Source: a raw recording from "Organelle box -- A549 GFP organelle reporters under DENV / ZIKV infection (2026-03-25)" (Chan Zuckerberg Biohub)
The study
Live A549 human lung adenocarcinoma cells, each well carrying one GFP-tagged organelle marker (NPM1, H2BC21, ACTB, SLC3A2 or G3BP1), were imaged in 3D every 6 h on a spinning-disk confocal, in two uninfected wells, one Dengue-infected well and one Zika-infected well per marker.

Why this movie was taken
It is one of 9 fields of Zika well D5 with the G3BP1 marker, part of a systematic collection and not chosen for what it shows. Left: GFP-tagged G3BP1, a marker for stress granules, as a maximum projection that may not span the whole cell depth (gamma 0.7; the brightest parts can saturate). Right: one plane of label-free phase, reconstructed from brightfield. Scale 0.353 µm per pixel. There are only 4 frames, at 0, 6, 12 and 18 h after the first; filming began a few hours after virus was added, with exact delay and dose not given. No channel reports which cells are infected. Cells can move, divide or detach unseen between frames. Bleaching, drift and focus are not corrected. Fields of one well may overlap and are not independent replicates. Dengue and uninfected movies share the layout and contrast.

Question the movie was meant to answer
In a Zika-exposed well, do the distribution and brightness of G3BP1 and the appearance of the cells change over 18 h, and if so when and in which cells?

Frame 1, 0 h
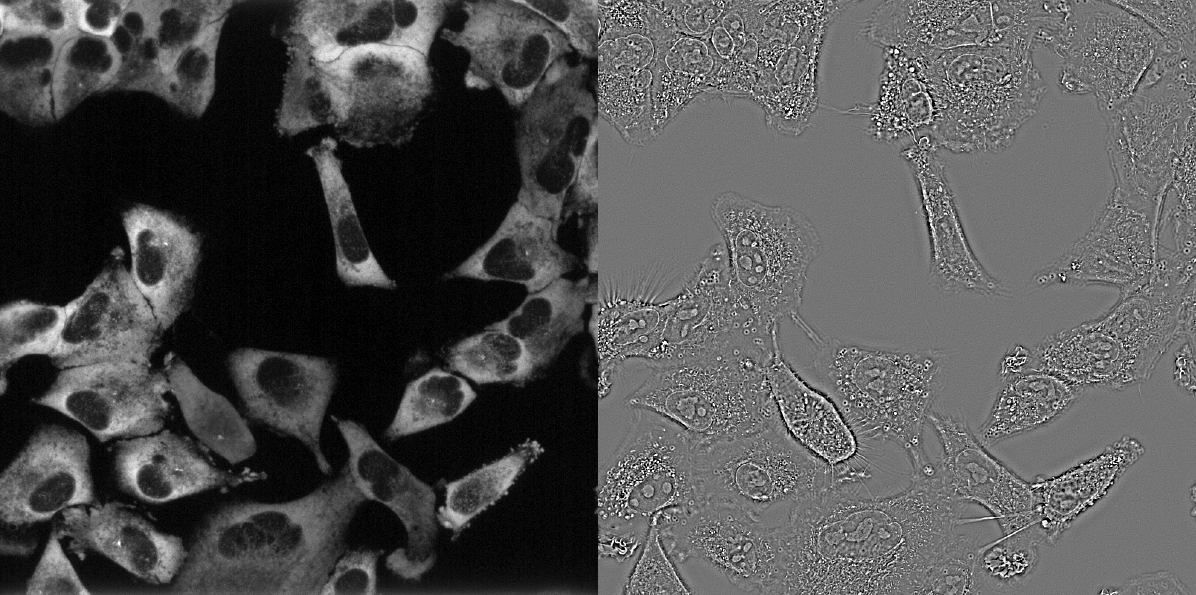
These A549 lung carcinoma cells hold G3BP1 mostly dispersed through the cytoplasm, the usual state of cells that are translating actively. G3BP1 binds RNA and small ribosomal subunits. In other work, when stress kinases such as PKR phosphorylate eIF2α and ribosomes run off their mRNAs, the exposed RNA drives G3BP1 to condense into stress granules. Zika replicates on ER membranes and makes double-stranded RNA that can trigger PKR, yet flaviviruses often suppress granule assembly, and Zika capsid has been reported to bind G3BP1 (PMC6613768). The movie therefore tests whether G3BP1 condenses, stays dispersed or changes in level, and whether cells deteriorate.

A few hours after virus addition, nearly every cell shows smooth cytoplasmic G3BP1 around a dark nucleus. A few cells carry one or several tiny perinuclear puncta, too sparse to call a stress-granule response; cells in uninfected wells carry them too. G3BP1 level varies from cell to cell, probably through reporter expression and cell thickness. One slender cell has even G3BP1 with no nuclear exclusion, and in phase it is sharply outlined with no visible nucleus or nucleoli. It is probably in or near mitosis, with its nuclear envelope broken down, since dividing cells in uninfected wells look alike; a thick cell or a damaged nuclear barrier is also possible.

Most cells are spread in loose islands with distinct nuclei and nucleoli, some trailing retraction fibres. There is no widespread damage, and infected cells cannot yet be identified.

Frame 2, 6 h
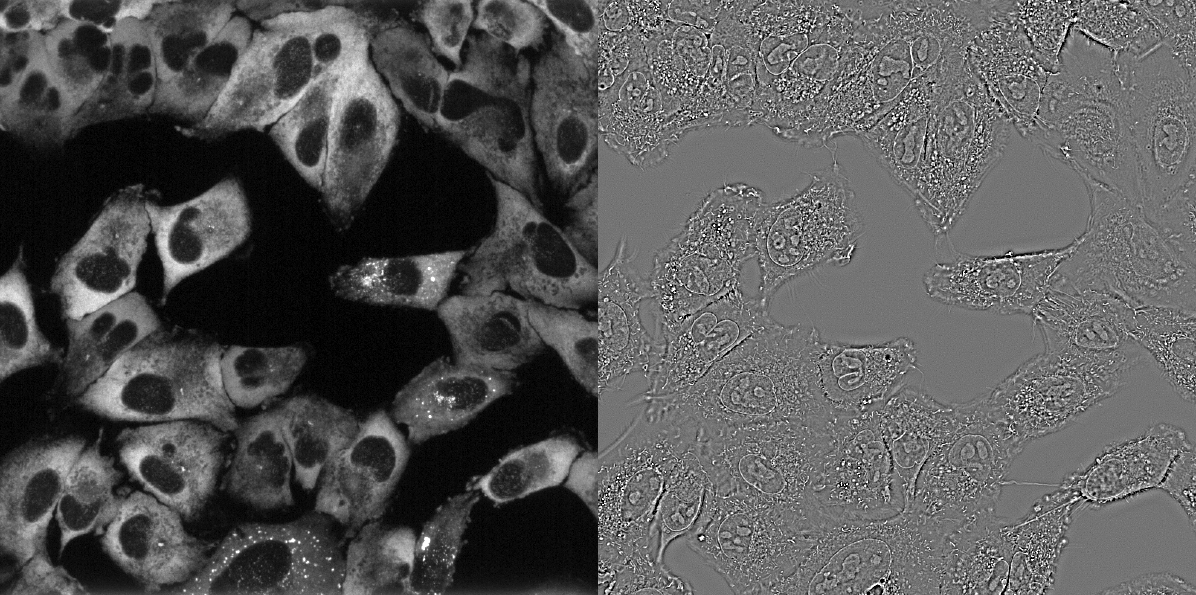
A minority of cells have now condensed G3BP1 into cytoplasmic granules, the first clear stress-granule-like response. About four cells carry many bright puncta, typically about 1 µm across: a slender cell at the edge of the gap, one further down the same island, a very large cell, and a narrow cell near it. The large cell is probably the one that held smooth G3BP1 at 0 h, so its granules formed within these 6 h. Diffuse G3BP1 persists between the puncta, so condensation is partial.

Neighbours in the same medium stay smooth, which argues for a trigger inside individual cells. Viral double-stranded RNA activating PKR would fit. So would RNase L, which in A549 cells given double-stranded RNA produces small G3BP1 bodies without PKR (PMC7008361); G3BP1 alone cannot tell these from stress granules. Smooth cells could be uninfected, not yet responding, or infected with assembly suppressed.

Granule-bearing cells remain attached, with intact nuclei and nucleoli in phase, so condensation comes without obvious damage. Meanwhile the islands have rearranged and filled in, by migration and perhaps division. No cell now clearly lacks nuclear exclusion, but the earlier one cannot be traced.

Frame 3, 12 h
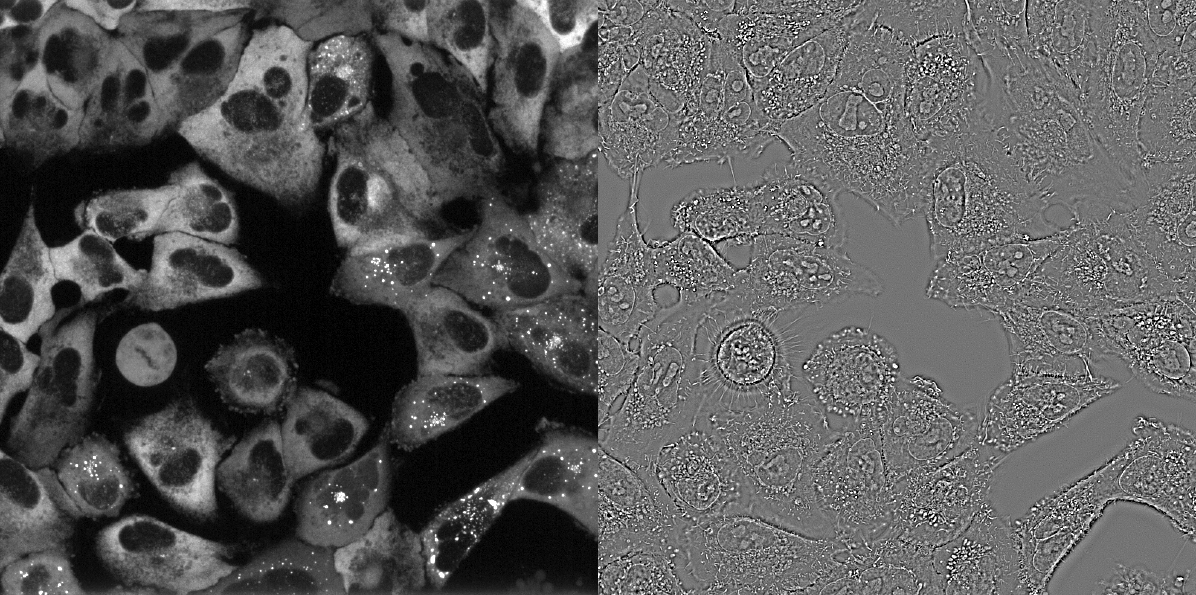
The granule response is spreading through the population: about a dozen cells now hold many G3BP1 condensates, against about four at 6 h. Several adjoin one another on the island right of the gap, while others appear singly among smooth neighbours. This staggered, cell-by-cell onset fits infections reaching a sensor-activating RNA load at different times, through PKR or RNase L, though nothing here identifies infected cells.

The cell at the edge of the gap, the one further down that island and the large cell probably still carry granules from 6 h, so the stress is sustained or recurring; cycles of dissolution could go unseen. Some cells now have clustered puncta beside the nucleus, suggesting that condensates fuse or gather there. One cell without granules instead holds a smooth, compact G3BP1 patch against its nucleus, so redistribution is not only into granules.

One smooth cell is in metaphase, its chromosome plate excluding G3BP1 and retraction fibres holding it down, so division continues. A nearby cell has contracted with a ruffled margin and a perinuclear G3BP1 ring, perhaps stressed or respreading. Granule-bearing cells remain attached, without clear lysis.

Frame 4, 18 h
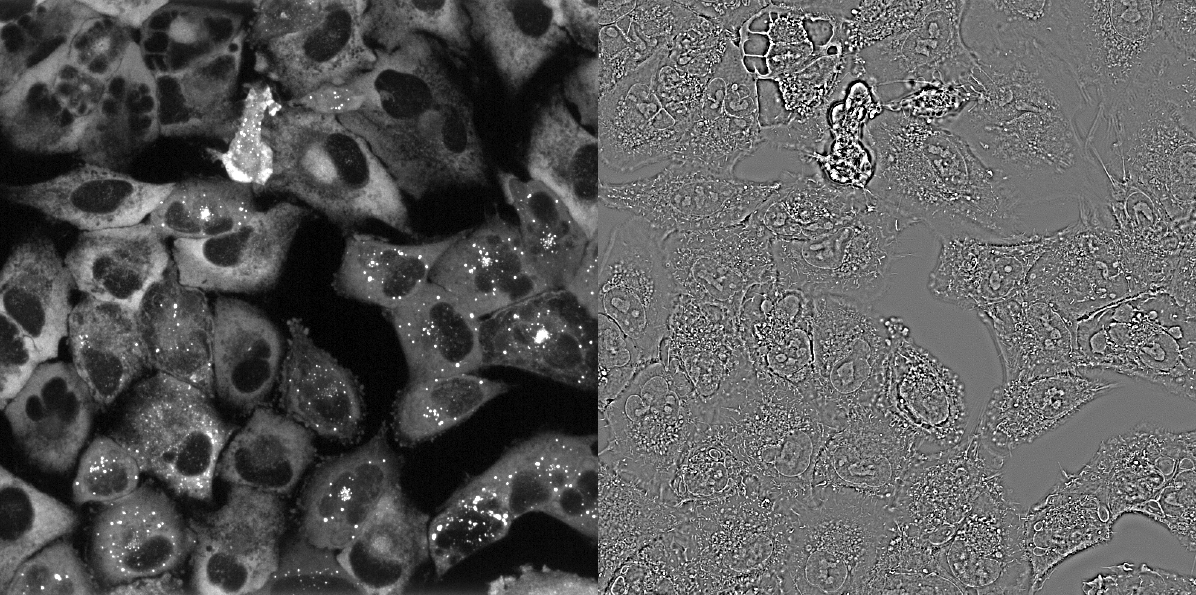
The granule response has grown again, to about twenty G3BP1-condensing cells, and the first clear cell damage appears. On the island right of the gap, a cell that was smooth at 12 h between granular neighbours has now condensed G3BP1, so cells are still being recruited. At least six cells probably carry granules over from 12 h, several with a large cluster beside the nucleus, again suggesting fusion or transport. The contracted, ruffled cell has probably elongated and filled with granules, favouring stress over simple respreading.

One cell has collapsed into a shrunken, highly refractile body with concentrated G3BP1 and puncta, and is probably dying. Beside it lies a second, smaller contracted cell with puncta and dimmer G3BP1, about where the granular neighbour stood at 12 h. The collapsed cell may therefore be the large one that was smooth then, so granules need not have preceded collapse by long.

At the upper left, one or two adjoining cells without obvious granules have opened large, sharply bounded compartments, roughly 7–16 µm across and empty of G3BP1, most likely vacuoles. Their neighbours hold smaller pockets, but the other dark lobes there are lobed nuclei, already present earlier. Zika causes ER-derived vacuolation in other cells (PMC6971992), which would fit, but other swelling is possible. The metaphase cell is gone; two adjoining granule-bearing cells near its place could be its daughters, but cannot be traced. Many cells remain smooth, and infection is still unproven.

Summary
G3BP1 senses ribosome-free RNA: when translation initiation stalls, exposed mRNA can drive this dispersed protein into stress granules. At 0 h nearly all cells kept G3BP1 smooth and cytoplasmic, with only sparse tiny puncta. By 6 h about four cells held many granules, by 12 h about a dozen and by 18 h about twenty, always beside smooth neighbours. Granules appeared again at successive time points in probably the same cells, so the stress was lasting or recurrent; by 12–18 h some had gathered into large clusters beside the nucleus, through fusion or transport. Most granular cells stayed attached with intact nuclei, and a smooth cell was in metaphase at 12 h. Damage came late: at 18 h one cell had collapsed into a refractile body, another beside it had shrunk, and one or two held large vacuole-like compartments. Zika RNA activating PKR, or RNase L, at different times in different cells would explain the staggered onset. In A549 cells given double-stranded RNA, RNase L makes small G3BP1 bodies distinct from stress granules (PMC7008361). The movie shows neither infection nor the activity of either sensor.

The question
Largely answered for the well, not for single cells. G3BP1 distribution clearly changes: condensation is absent or minimal at 0 h, begins in a minority between 0 and 6 h and spreads through 12 and 18 h, most densely on the island right of the gap. Many cells remain smooth throughout. Two other fields of this well show a similar course, whereas one field from each uninfected well kept G3BP1 smooth for 18 h, with no many-granule cells and no comparable vacuoles; one Dengue field showed fewer granular cells. Shared imaging or culture stress is therefore an unlikely cause, though with one Zika well a well-specific effect remains possible. Brightness is less certain: puncta brighten locally, but granular and smooth cells overlap widely in diffuse signal, and average cell brightness fell only about a tenth, with bleaching uncorrected. The collapsed cell's brightness probably reflects compaction. Cell appearance changes mainly at 18 h, in only a few cells. Naming infected cells needs an infection marker.

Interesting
1. At 12 and 18 h some granule-free cells gather G3BP1 into a smooth, compact patch beside the nucleus. This could be a viral replication region recruiting G3BP1, which has been found with Zika replication complexes (PMC6613768), or simply thick, Golgi-rich cytoplasm. Bright patches were prominent in the Dengue field at 18 h, while uninfected cells showed at most a more diffuse perinuclear brightening. The patch is clear, its meaning speculative. Staining for dsRNA, NS3 and Golgi would decide.

2. The one or two strongly vacuolated cells at 18 h lack obvious granules. Infected cells may follow separate courses, one with condensation and one with ER swelling and suppressed granules. Confidence is low, with so few cells, although another field of this well also had vacuolated cells at 18 h. An ER or endolysosomal marker combined with viral staining, imaged every few minutes, would test this and show whether vacuolation precedes collapse.

3. Granular cells adjoin one another on the right-hand island, with a smooth cell between them recruited by 18 h. Local viral spread, shared lineage or paracrine interferon raising PKR or the RNase L pathway could explain it; in A549 cells, Zika-induced eIF2α phosphorylation needed PKR but not type I interferon (PMC10653888), which weakens an interferon-PKR route. The clustering is moderately convincing, its cause unknown. Spatial statistics across independent wells, neutralising antibody, JAK inhibition and knockouts of PKR and RNase L would separate these.

